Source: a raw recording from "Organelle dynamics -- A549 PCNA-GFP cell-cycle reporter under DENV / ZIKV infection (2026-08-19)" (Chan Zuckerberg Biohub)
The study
Live A549 human lung adenocarcinoma cells, endogenously tagged with PCNA-GFP, were left uninfected (well B2) or infected with dengue (B3) or Zika virus (B4), both at MOI 5, with 25 fields per condition. Imaging was in 3D on the mantis label-free and light-sheet microscope; 70,000 cells were seeded per well.

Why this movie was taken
It is one field of the Zika condition in a collection made to follow the cell-cycle reporter and label-free cell appearance during infection. It was not chosen for what it shows. Left: PCNA fluorescence (white), a reporter of S-phase DNA replication foci, shown as a projection that may not span the whole cell depth (gamma 0.55; brightest parts can saturate). Right: reconstructed phase of the same field, one plane. There are 67 frames, 30 min apart, from 5 h to 38 h after infection; 0.227 µm per pixel. No channel reports which cells are infected. Bleaching, drift and focus are uncorrected. Fields of one well can overlap, so they are not independent replicates.

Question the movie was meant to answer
No specific question is stated. Neutrally: how do the PCNA signal, nuclei, cell-cycle behaviour and cell appearance change, if at all, over this period, and how do they compare with uninfected and dengue fields?

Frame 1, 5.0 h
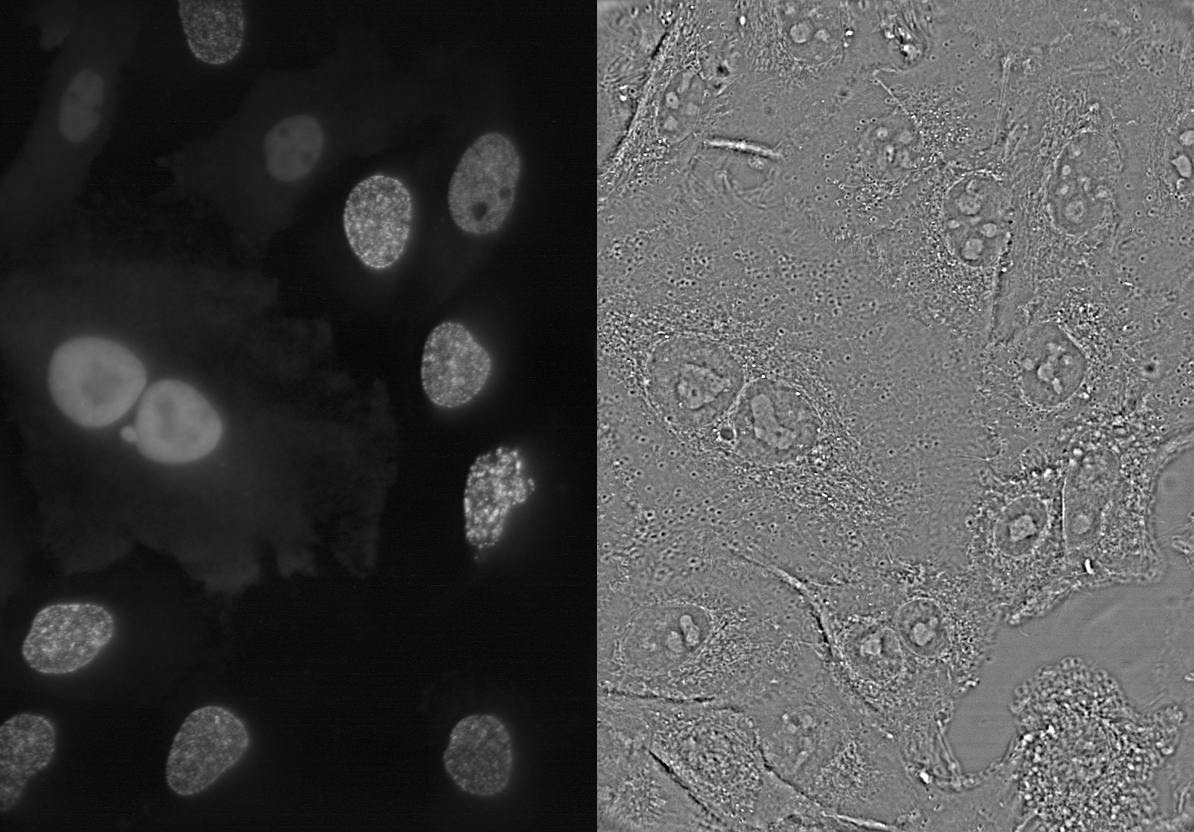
These are human lung adenocarcinoma cells whose DNA-replication clamp, PCNA, carries GFP. PCNA rings are loaded onto DNA at replication forks, so the protein gathers into foci during S phase and is mostly diffuse in the nucleus in G1 and G2. In other work, many fine foci mark early S and fewer, coarser ones late S. Zika virus replicates its RNA on ER membranes in the cytoplasm, so any effect on nuclear replication would be indirect. The movie can show whether S-phase progression, division or cell integrity changes, but not which cells are infected.

At 5 h, most PCNA-positive cells appear to be replicating DNA, with foci peppering their nuclei. One irregular nucleus carries coarse, bright foci, perhaps late S or replication stress. Two dim nuclei with diffuse PCNA and dark nucleolar gaps are probably in G1. A very large, spread cell has two big, evenly bright nuclei and a small body beside them, probably a micronucleus; it is outside S phase, possibly G2, after an earlier failed division. Phase shows several nuclei with no detectable PCNA, perhaps quiescent or poorly tagged cells. The layer is mostly spread and intact, with a heavily granular cell beside a gap; none of this can yet be attributed to Zika.

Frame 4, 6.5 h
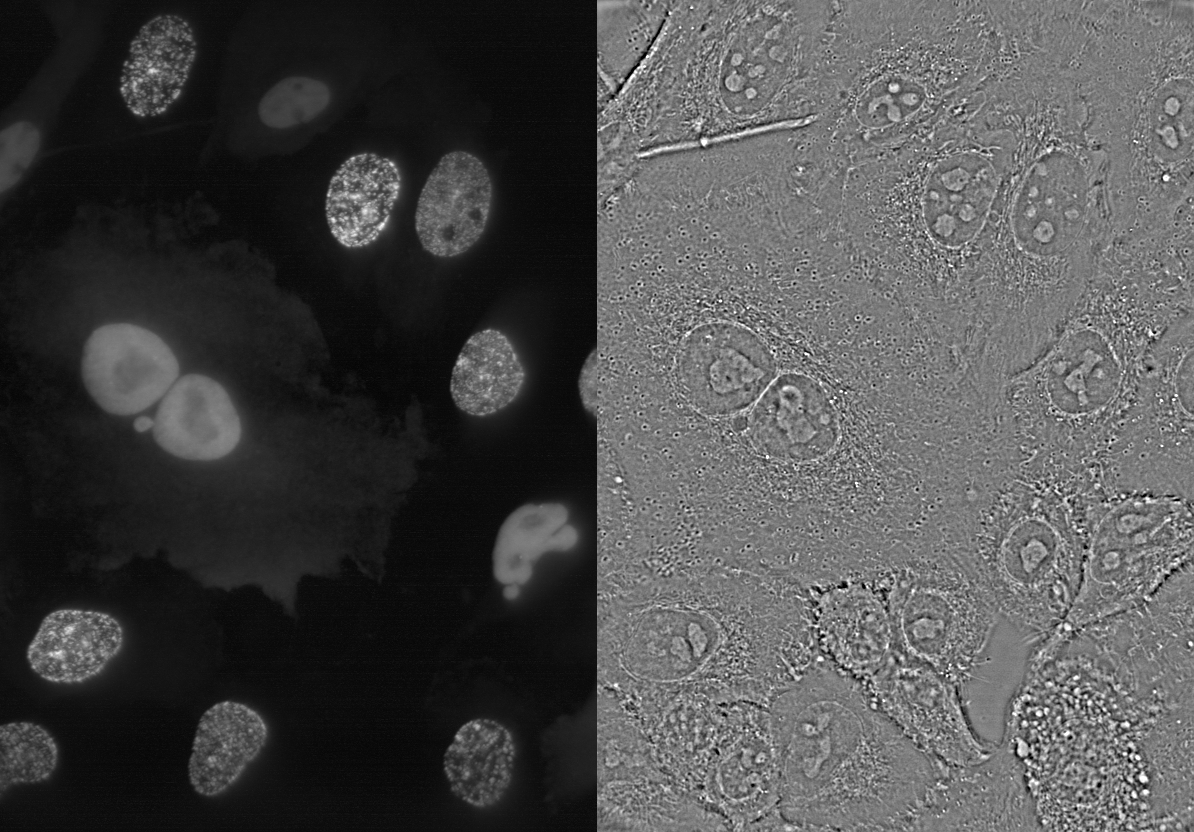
The cell with the lobed nucleus finishes DNA replication: its coarse PCNA foci persist at 5.5 h, shrink to a few points over a diffuse background by 6.0 h, and are gone by 6.5 h. PCNA has probably been unloaded from finished forks and returned to the nucleoplasm, so this looks like late S passing into G2. That makes replication stress a less likely reading of the earlier coarse foci, although the lobes and attached small bodies still suggest an abnormal nucleus. Several neighbours stay in S phase, and their foci become more contrasted, consistent with further progress. The binucleate cell remains diffuse.

Near the gap, a cell without detectable PCNA-GFP retracts, appears as two rounded daughters at 6.0 h, and these respread by 6.5 h. Another such cell at the lower edge probably divides too. These cells are therefore cycling and probably lack visible tag, rather than being quiescent as suggested earlier. Replication and division continue in this Zika-exposed field, but the infection status of these cells is unknown.

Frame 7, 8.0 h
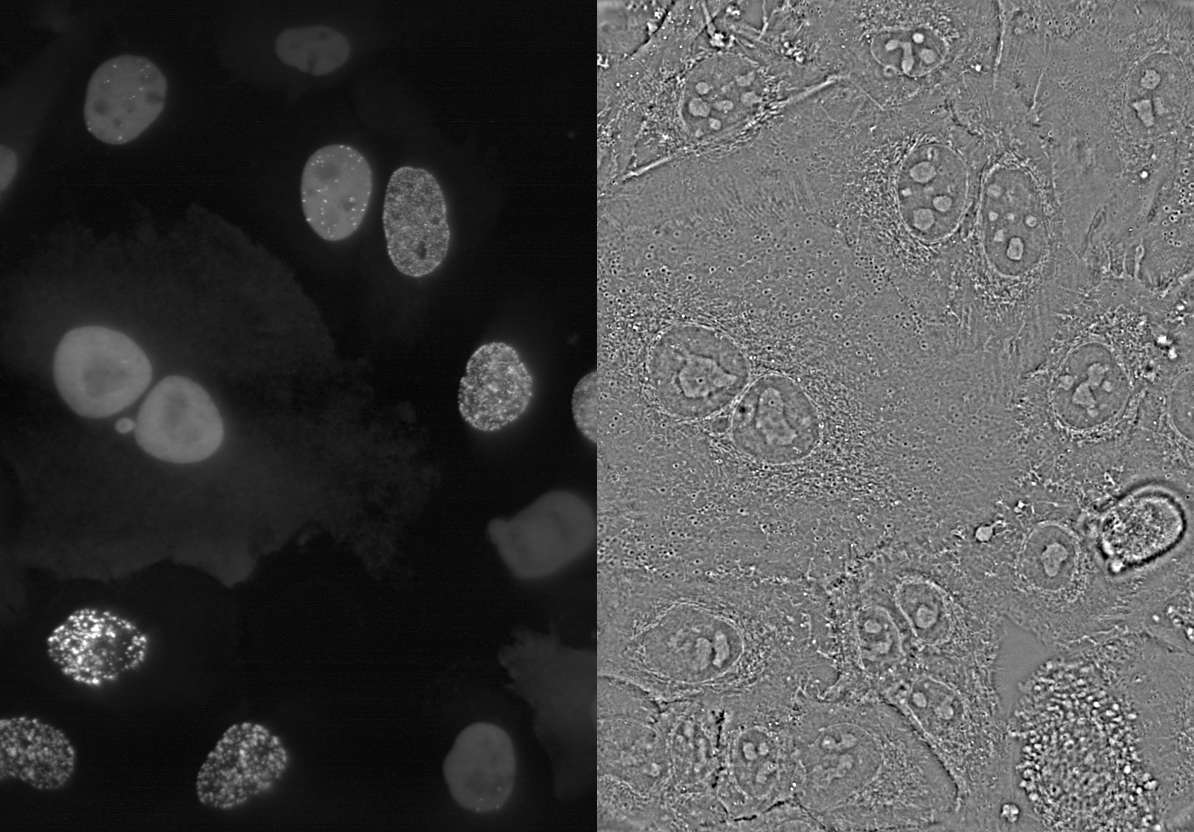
Three more cells reach the end of DNA replication. In the two upper ones, PCNA gathers into fewer, coarser, brighter foci through 7.5 h. By 8.0 h only scattered points remain over a restored diffuse pool, many of them near the nuclear edge. Probably the last heterochromatin clusters fire together, then PCNA is unloaded within about half an hour. The lower cell does this earlier, with a few points at 7.5 h and none by 8.0 h. A lower-left cell is now at the coarse stage, while the neighbour of the upper pair keeps fine foci, so the population is not fully synchronous.

The cell with the lobed nucleus rounds up by 7.5 h, and its PCNA spreads dimly through the whole cell. This suggests nuclear envelope breakdown at mitotic entry, only about an hour after its last foci vanished. That would be a short G2, and no chromosome alignment is resolved, so death with a leaky nucleus remains possible. The binucleate cell stays diffuse.

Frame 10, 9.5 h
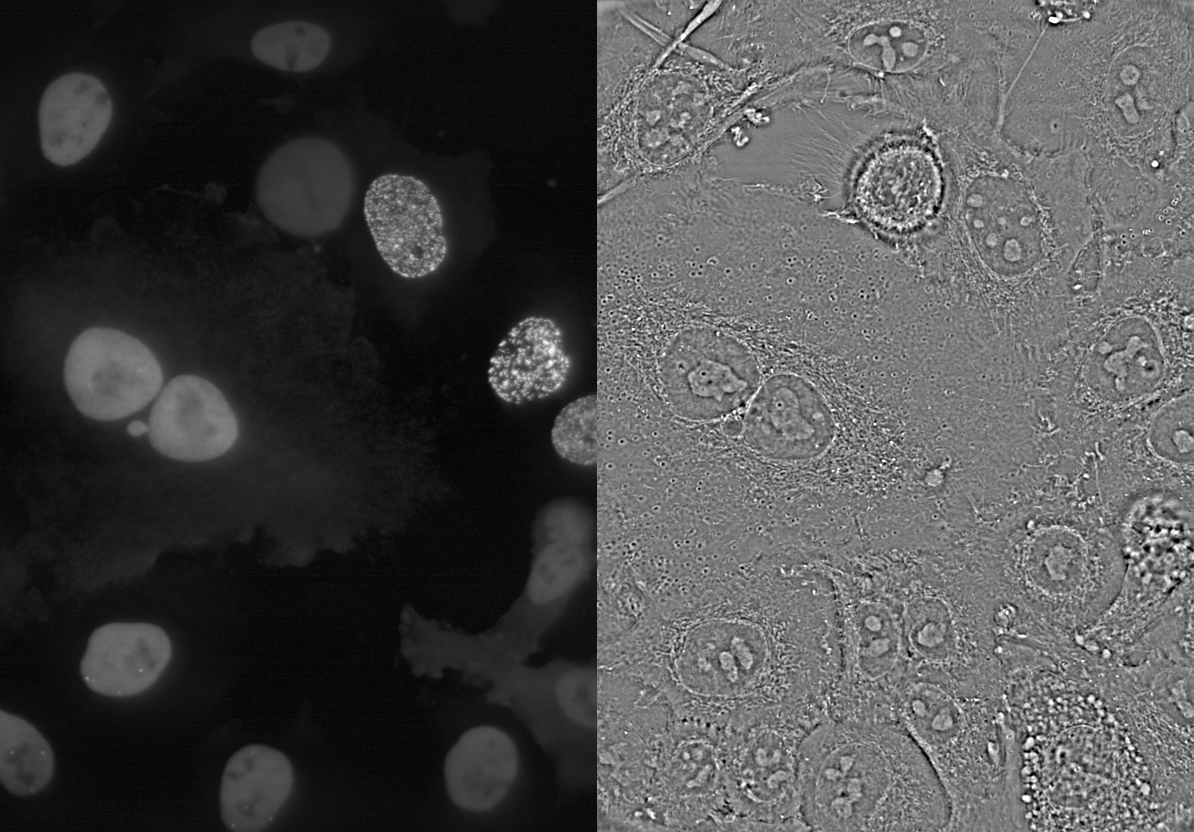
The cell with the lobed nucleus divides, so the mitotic reading of its rounding was right and death with a leaky nucleus becomes unlikely. It becomes two rounded daughters by 8.5 h, which begin respreading by 9.0 h. A second cell, the one of the two upper finishers that lies beside the still-replicating neighbour, follows the same path. Its last PCNA points linger at 8.5 h and are gone by 9.0 h. By 9.5 h it is round, anchored by retraction fibres, with dim PCNA throughout the cell, so its nuclear envelope has probably broken down. G2 again looks very short, about an hour, yet two cells that ended S phase at around the same time are still in interphase, so its length varies.

Three lower cells finish replication in turn, their coarse foci giving way to sparse points over a diffuse pool at 8.5, 9.0 and 9.5 h. The right-hand S-phase cell now reaches the coarse stage, while the dividing cell's neighbour still has finer foci. The binucleate cell stays diffuse. There is no sign here of a replication block.

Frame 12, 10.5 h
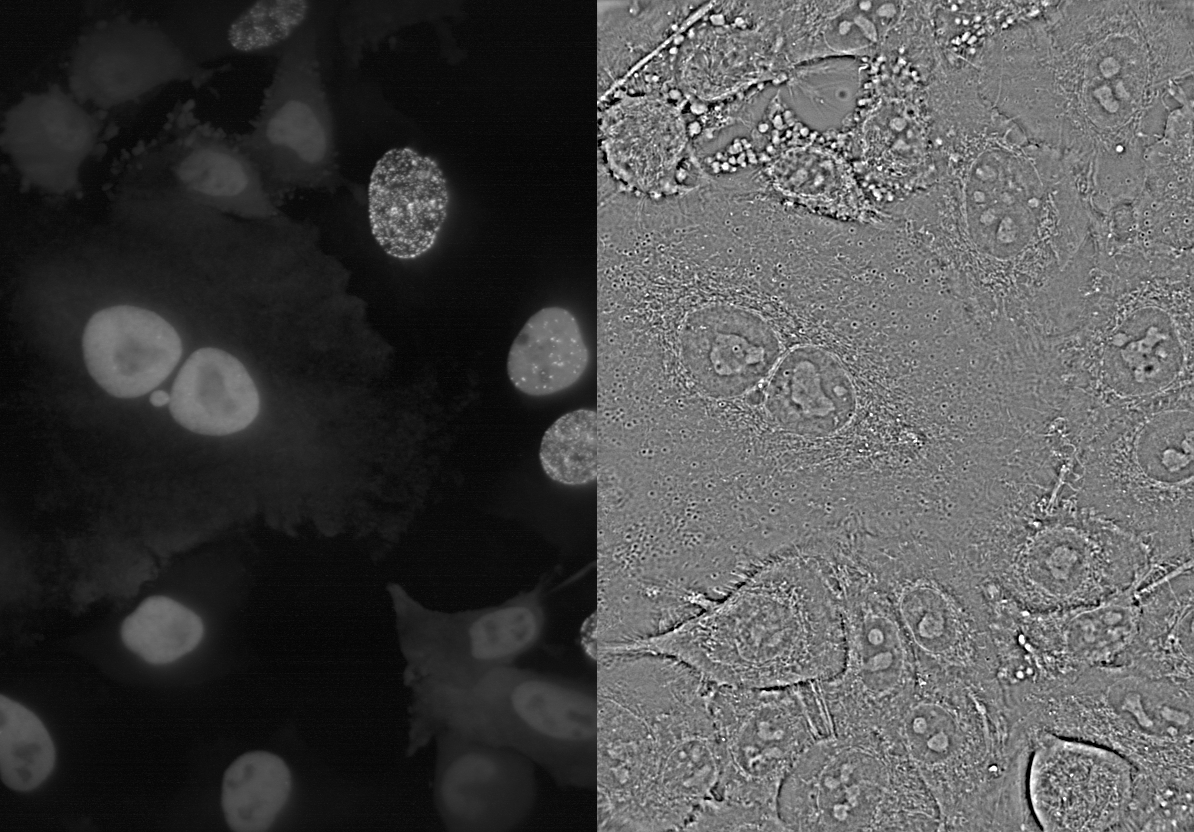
Several cells move from G2 through mitosis while another starts replicating. The cell rounded at 9.5 h has split by 10.0 h into two blebbing daughters with PCNA throughout. By 10.5 h they are respreading and PCNA is concentrating in their nuclei, indicating that nuclear envelopes and import have been rebuilt. The upper-left cell goes from an intact nucleus at 9.5 h to dispersed PCNA at 10.0 h and apparently two daughters at 10.5 h, so its mitosis is fast. A lower-right cell rounds up as its PCNA dims and disperses, and the lower-left cell retracts around a more compact nucleus, probably preparing to divide.

The topmost nucleus, diffuse until 10.0 h, acquires many foci by 10.5 h, consistent with loading of PCNA at S-phase entry and with prior G1. The right-hand cell does the reverse: its coarse foci fall to scattered points as replication ends. The binucleate cell remains diffuse. Both entry into and exit from S phase thus continue in this Zika-exposed field.

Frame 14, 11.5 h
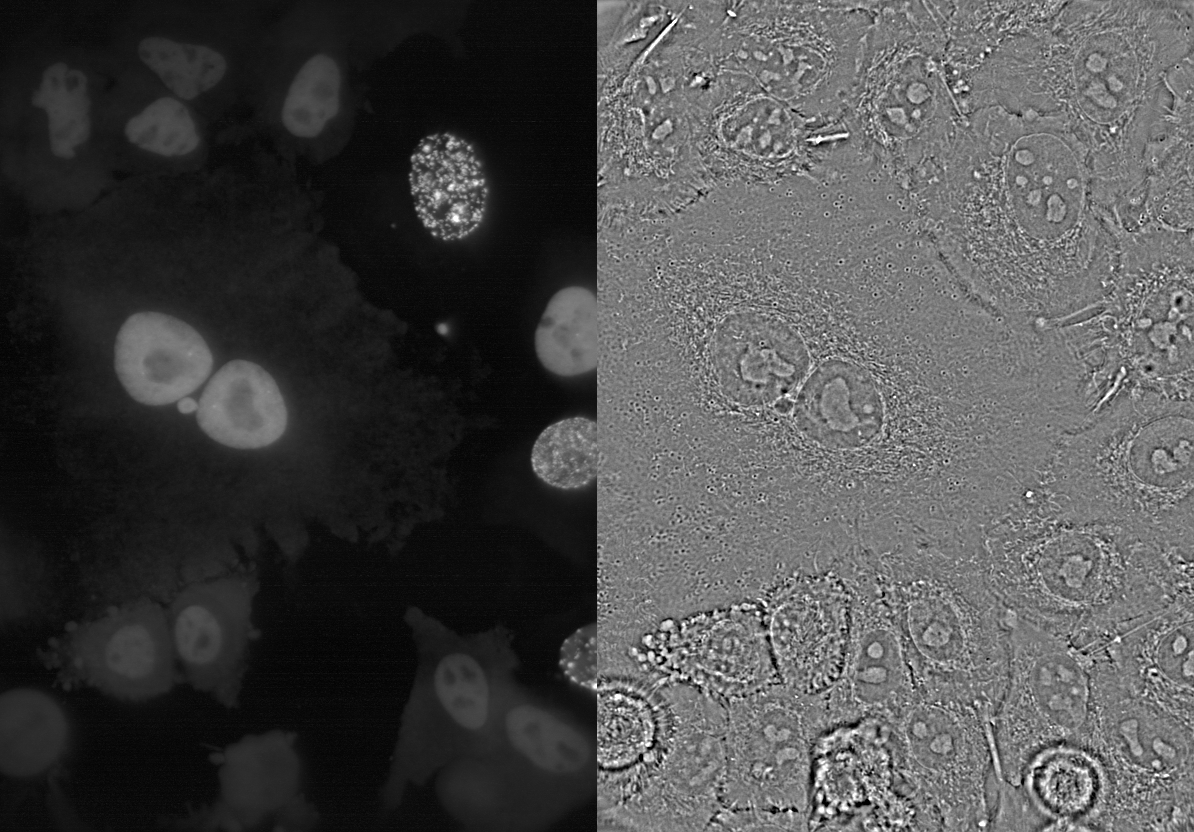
A cohort of lower cells that finished replication between about 8.5 and 9.5 h is now reaching mitosis, probably after a G2 of roughly two hours. The retracted cell still has a compact, PCNA-filled nucleus at 10.5 h; by 11.0 h it is two blebbing daughters with dispersed PCNA, and by 11.5 h they respread as PCNA returns to re-forming nuclei. Envelope breakdown and chromosome separation thus fit within about 30 min. The far-left cell rounds with dim, dispersed PCNA at 11.5 h. The bottom cell also loses its nuclear PCNA and contracts irregularly; mitosis is likely, but death is not excluded. The lower-right cell remains rounded and undivided, so its mitosis is slower.

The four upper daughters flatten and refill their nuclei with diffuse PCNA, as expected for early G1. The upper S-phase nucleus gathers PCNA into coarser clusters as it moves toward late S, while the right-hand nucleus loses its last points and enters G2. The binucleate cell stays diffuse.

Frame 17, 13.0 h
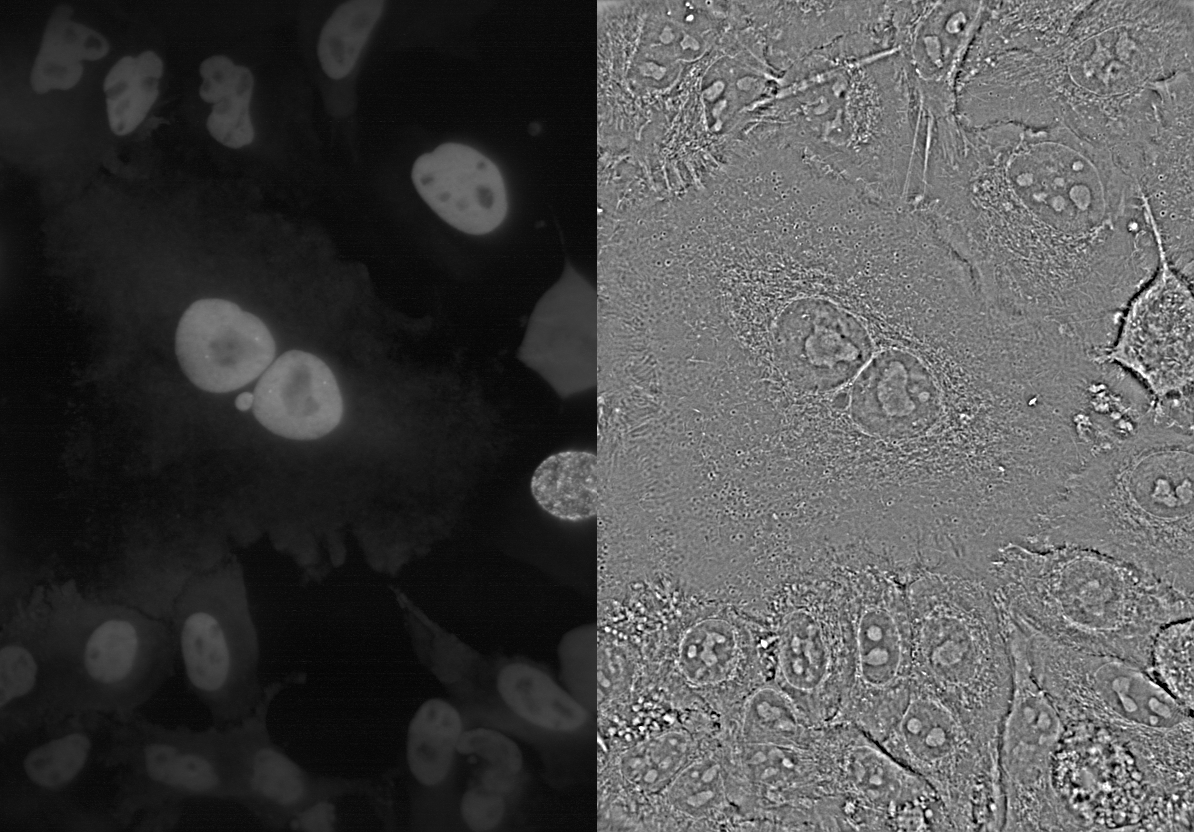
The lower mitoses resolve while more cells leave S phase. The bottom cell divides into two blebbing masses at 12.0 h and has spread daughters with PCNA-filled nuclei by 13.0 h, so death is ruled out. The far-left cell also appears to have divided. The lower-right cell gives rise to irregular, partly crescent-shaped nuclei under a still granular body, probably a slow or imperfect mitotic exit.

The upper S-phase nucleus keeps intense coarse foci at 12.0 h, scattered points at 12.5 h and none by 13.0 h, again showing rapid PCNA unloading. It had carried fine foci since the start, so its S phase lasted at least 7.5 h. It is not the topmost nucleus that entered S phase at 10.5 h, which left the field still replicating after 11.0 h.

The right-hand cell retracts and its PCNA spreads throughout, suggesting mitotic entry roughly 1.5–2 h after its last foci. Its lower neighbour is still replicating. The binucleate cell shows only sparse faint points, not an S-phase pattern.

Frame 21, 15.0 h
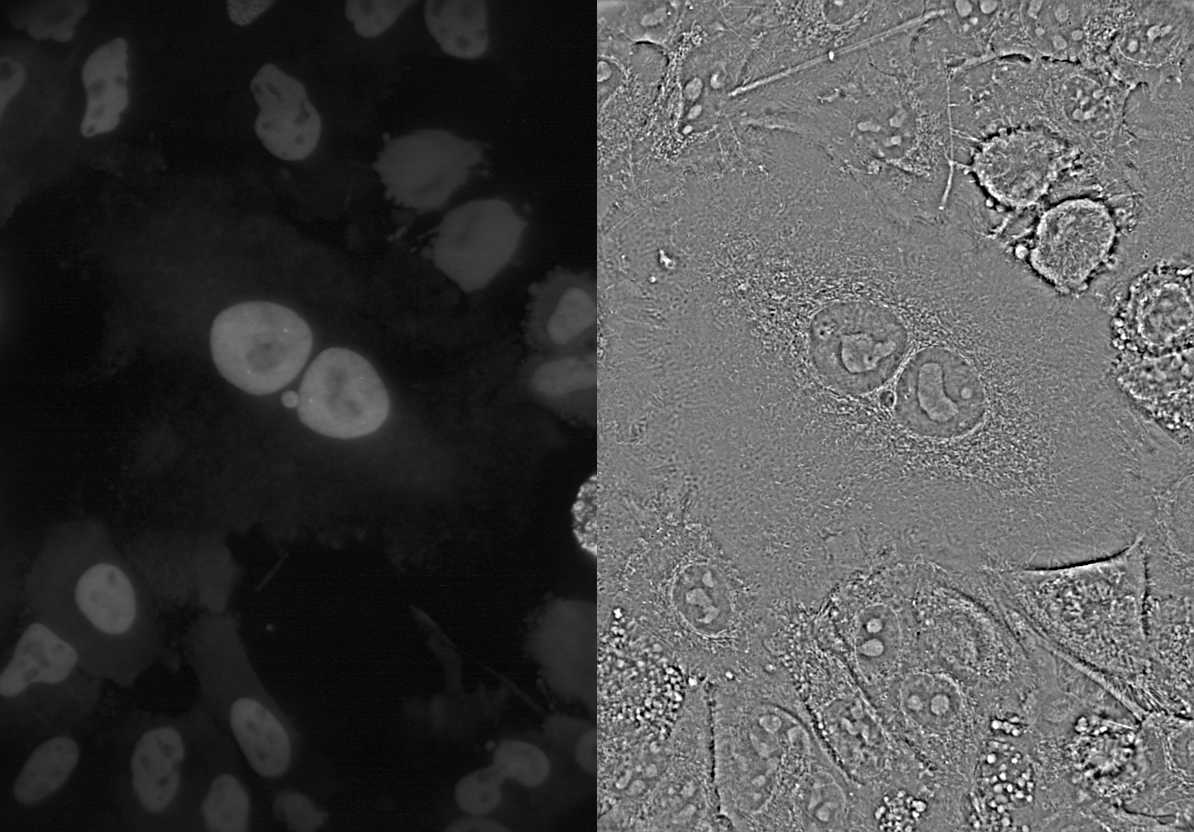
The upper cell that finished replication at about 13 h now runs through G2 into mitosis, giving an unusually clear view of prophase. Its nucleoli are distinct at 13.5 h but fade by 14.0 h. At 14.5 h the nucleus is compact and its PCNA is mottled, probably because condensing chromatin excludes the protein. By 15.0 h there are two blebbing daughters with PCNA throughout. Its G2 therefore lasted roughly 1.5–2 h.

The right-hand cell rounds fully at 13.5 h and splits by 14.0 h. PCNA is concentrating in its daughters' nuclei by 14.5–15.0 h, as import resumes. An upper-right cell without detectable PCNA also divides at 14.0 h. The lower neighbour keeps replicating with coarser foci. A lower-right nucleus remains bilobed, consistent with imperfect mitotic exit.

The binucleate cell keeps its nucleoli and diffuse PCNA with only a few points. After ten hours without replicating or dividing, arrest or a long G1 is more plausible than normal G2.

